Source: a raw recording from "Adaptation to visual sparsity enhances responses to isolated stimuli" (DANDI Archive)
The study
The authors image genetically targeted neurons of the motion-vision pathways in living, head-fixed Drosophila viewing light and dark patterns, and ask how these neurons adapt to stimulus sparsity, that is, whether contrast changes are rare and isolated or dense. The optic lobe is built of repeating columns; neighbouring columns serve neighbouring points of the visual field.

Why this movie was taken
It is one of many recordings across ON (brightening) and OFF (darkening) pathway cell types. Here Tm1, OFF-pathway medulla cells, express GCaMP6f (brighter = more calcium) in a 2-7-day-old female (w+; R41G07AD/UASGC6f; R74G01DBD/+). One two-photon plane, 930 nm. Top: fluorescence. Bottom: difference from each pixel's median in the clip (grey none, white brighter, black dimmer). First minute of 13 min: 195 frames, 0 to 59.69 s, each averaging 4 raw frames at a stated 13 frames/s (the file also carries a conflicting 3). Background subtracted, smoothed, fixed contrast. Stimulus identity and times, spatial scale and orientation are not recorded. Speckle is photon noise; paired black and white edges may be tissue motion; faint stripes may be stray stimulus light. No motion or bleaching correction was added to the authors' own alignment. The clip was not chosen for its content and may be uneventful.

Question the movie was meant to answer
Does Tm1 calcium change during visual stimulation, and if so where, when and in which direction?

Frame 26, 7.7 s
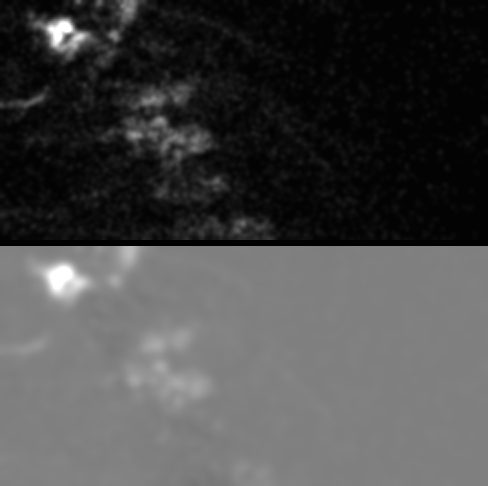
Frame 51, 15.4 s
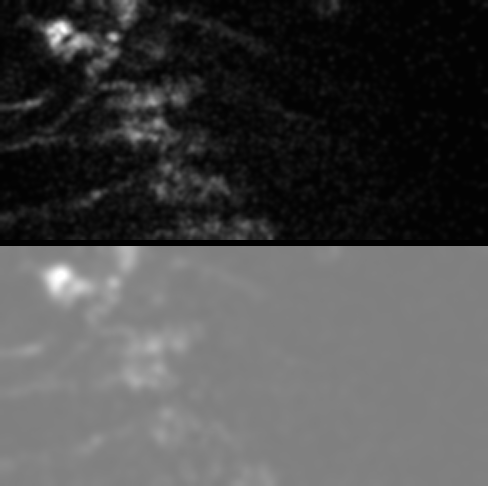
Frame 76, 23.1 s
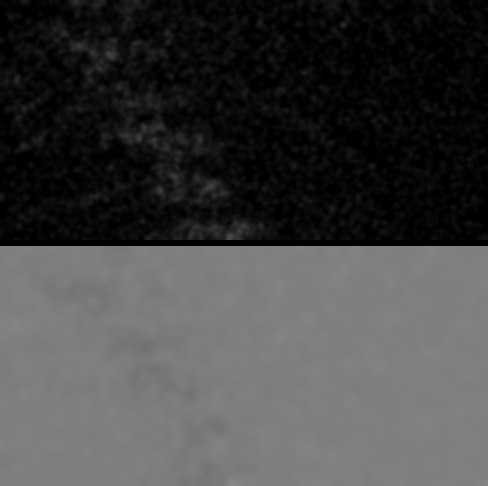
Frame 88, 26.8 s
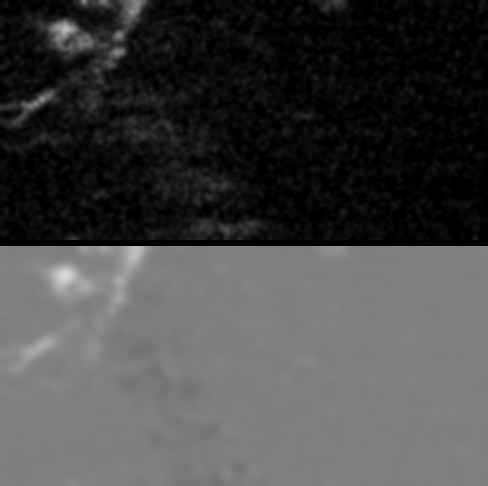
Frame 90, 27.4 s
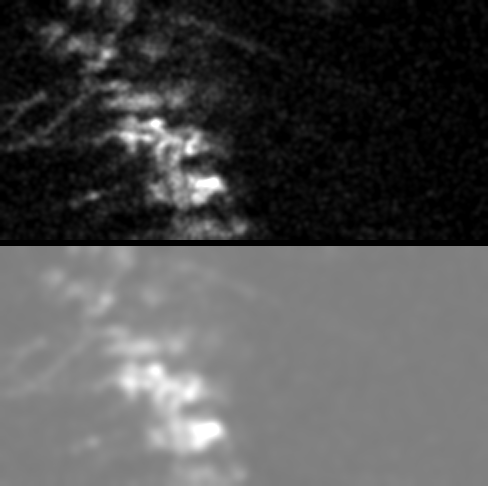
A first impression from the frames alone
The late phase of the rhythm may belong to one cell, not to a smooth delay along the band. Seen: in the first round the far-end signal at 4.9 s lies mainly in the branching arbor, together with the middle and cut-off clumps; the rounded cluster dominates later in each round. At 16.9 s the arbor is at least as raised as the rounded cluster, which is near a trough, while the neighbour near the cut-off end rises. The two also act separately elsewhere: arbor alone at 43.7-44.3 s, arbor before rounded cluster at 55.4 s, rounded cluster without much arbor at 57.8 s, then arbor catching up by 59.7 s. Inference: adjoining units at the same end keep different phases, so the 0.6 s lag in the notes need not mean a drifting pattern. A different receptive-field position, temporal filter or cell type are alternatives.

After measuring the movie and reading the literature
One fly cell cluster lags during shared flicker
In one fly's visual system, a bright cluster of Tm1 processes answered each of seven two-second cycles about 0.6 s later than the branches beside it, with no smooth delay along the tissue and almost no lag when four later sweeps of activity crossed the same spot.

The optic lobe is a map, so a lag along a band of Tm1 processes could mean a pattern drifting across neighbouring receptive fields. The first reader suspected that the late part of a 2 s rhythm belongs to one cluster. The observation holds in this fly; the reading needs narrowing.

The branching arbor leads the rounded cluster beside it in 7 of 7 cycles, by about 0.6 s. A core-only box, drawn after I found that my first box overlapped the arbor, gives 0.46-0.78 s. Clipping, light spill and stray light do not explain it. Frame averaging blurs onsets to 0.31 s but cannot make adjoining structures move in opposite directions. Lags along the band run early, middle, late, early, middle, middle, early, early: no smooth delay, though a weak trend with row remains (p 0.07).

Two changes follow. Lateness is graded: the stalk, a neurite and middle clumps are intermediate, and a cluster need not be one cell. And the other comparable Tm1 fly has no such late cluster (0 of 1), only a 0.37 s spread.

A drifting pattern is unlikely. In 2 of 2 L5 movies with the same time course, the rhythm is nearly synchronous, within 0.03-0.07 s, which suggests full-field flicker. In later sweeps, averaging opposite directions should remove position. The cluster is then late by only 0.02-0.12 s, against 0.64 s in the rhythm. This rests on four sweeps whose directions are inferred, and across ROIs sweep time still relates weakly to flicker phase (rho 0.35-0.40, not significant).

Later units have larger flicker responses relative to their sweep responses. With phase and amplitude taken from separate cycles, rho is 0.77 (16 ROIs) and 0.79 (18 ROIs, second fly). In this movie the relation loses significance when ROIs are spaced widely and the top two removed (0.53, p 0.14).

Unequal wide-field suppression would fit, at about 0.4, but it is untested. Screen-edge geometry, an off-target cell and mixed light/dark responses remain open, because stimuli and receptive fields are not recorded.

The nearest paper opened says Tm1 kinetics are similar across columns while Tm9 varies. What is left as new is a Tm1 example of lag in a rhythm but little in sweeps. The source paper's full text was not available. It is a modest lead: one strong cluster in one fly, and a graded relation in two.

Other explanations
1. Drifting pattern reaching receptive fields in turn. For: sweeps cross the band in order; round is among the earliest in the 27 s sweep and the last in the 39 s sweep; its weak row trend. Against: L5 near-synchrony, in other flies; non-monotonic phase; sweep latencies explain 0.37 of phase variance. Probability 0.1.
2. Screen-edge effect: a receptive field at the edge of the stimulated area lacks part of its surround. For: round, stalk and upper-left neurite form the earliest group at 26.6 s and are all late in the rhythm. Against: interior clumps at -0.25 s are late too. Overlaps with the best explanation. Probability 0.3.
3. Off-target cell or a slow filter. For: 2 s plateau at 57.5 s; core flicker/sweep ratio 1.03 against 0.06-0.28 for the other boxes; no matching cluster in the second Tm1 fly. Against: direction-averaged sweep timing is late by at most 0.12 s. A cell slow only for wide stimuli remains possible. Probability 0.25.
4. Mixed light and dark responses per cycle. For: early Tm1 units sit about half a cycle from L5, round in between. Against: needs clock alignment across flies; polarity unknown. Probability 0.2.
5. Clipping, spill, stray light, motion. First three tested and rejected; motion unlikely. Probability 0.03.

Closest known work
Nearest: PMC10882054 (opened in passages). Tm9 varies between columns in receptive-field size and temporal responses; Tm1 and Tm2 are said to have similar kinetics across columns and flies. Same: timing variability within an OFF-pathway type. What is left as new: a Tm1 example, with a lag in the rhythm but little in sweeps, strong in one cluster of one fly.
PMC12957902 (opened in passages): review calling Tm1 and Tm2 more stereotyped than Tm9.
PMC8371135 (opened in passages): Tm1 responds to OFF bars in a confined region and not to ON bars; strengthening the Tm9 surround lowers full-field OFF responses. Differs: Tm9, amplitude not lag.
PMC13211874 (opened in passages): wide-field C2 contacts Mi1 and Tm1, and silencing C2 raises and slows Mi1 responses. A possible circuit parallel, not shown for Tm1 in the passages read.

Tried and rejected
Smooth phase gradient: not supported. Clipping, spill and stray light as cause: rejected. My own first round box mixed in neighbouring arbor signal during sweeps; replaced by a core-only box, conclusion unchanged. Intrinsic slowness for all stimuli: not supported. Two-waveform mixture: explains only about 0.3-0.75 of variance, not adopted. NMF: later components not clean single cells. Fixed-window half-rise jumped between cycles for some ROIs; per-cycle sine fits used instead. Late top cluster in rec_16123870: not found. L5 test of the ratio relation: uninformative.

Averaging: each frame is 0.31 s, so the lag is about two frames. Averaging and background subtraction act on all ROIs alike and could not create opposite signs within a frame, but they blur onsets. The one-minute excerpt gives seven cycles and one sweep per direction. Times assume 13 frames/s; at the conflicting 3 they stretch 4.3-fold without changing the order.

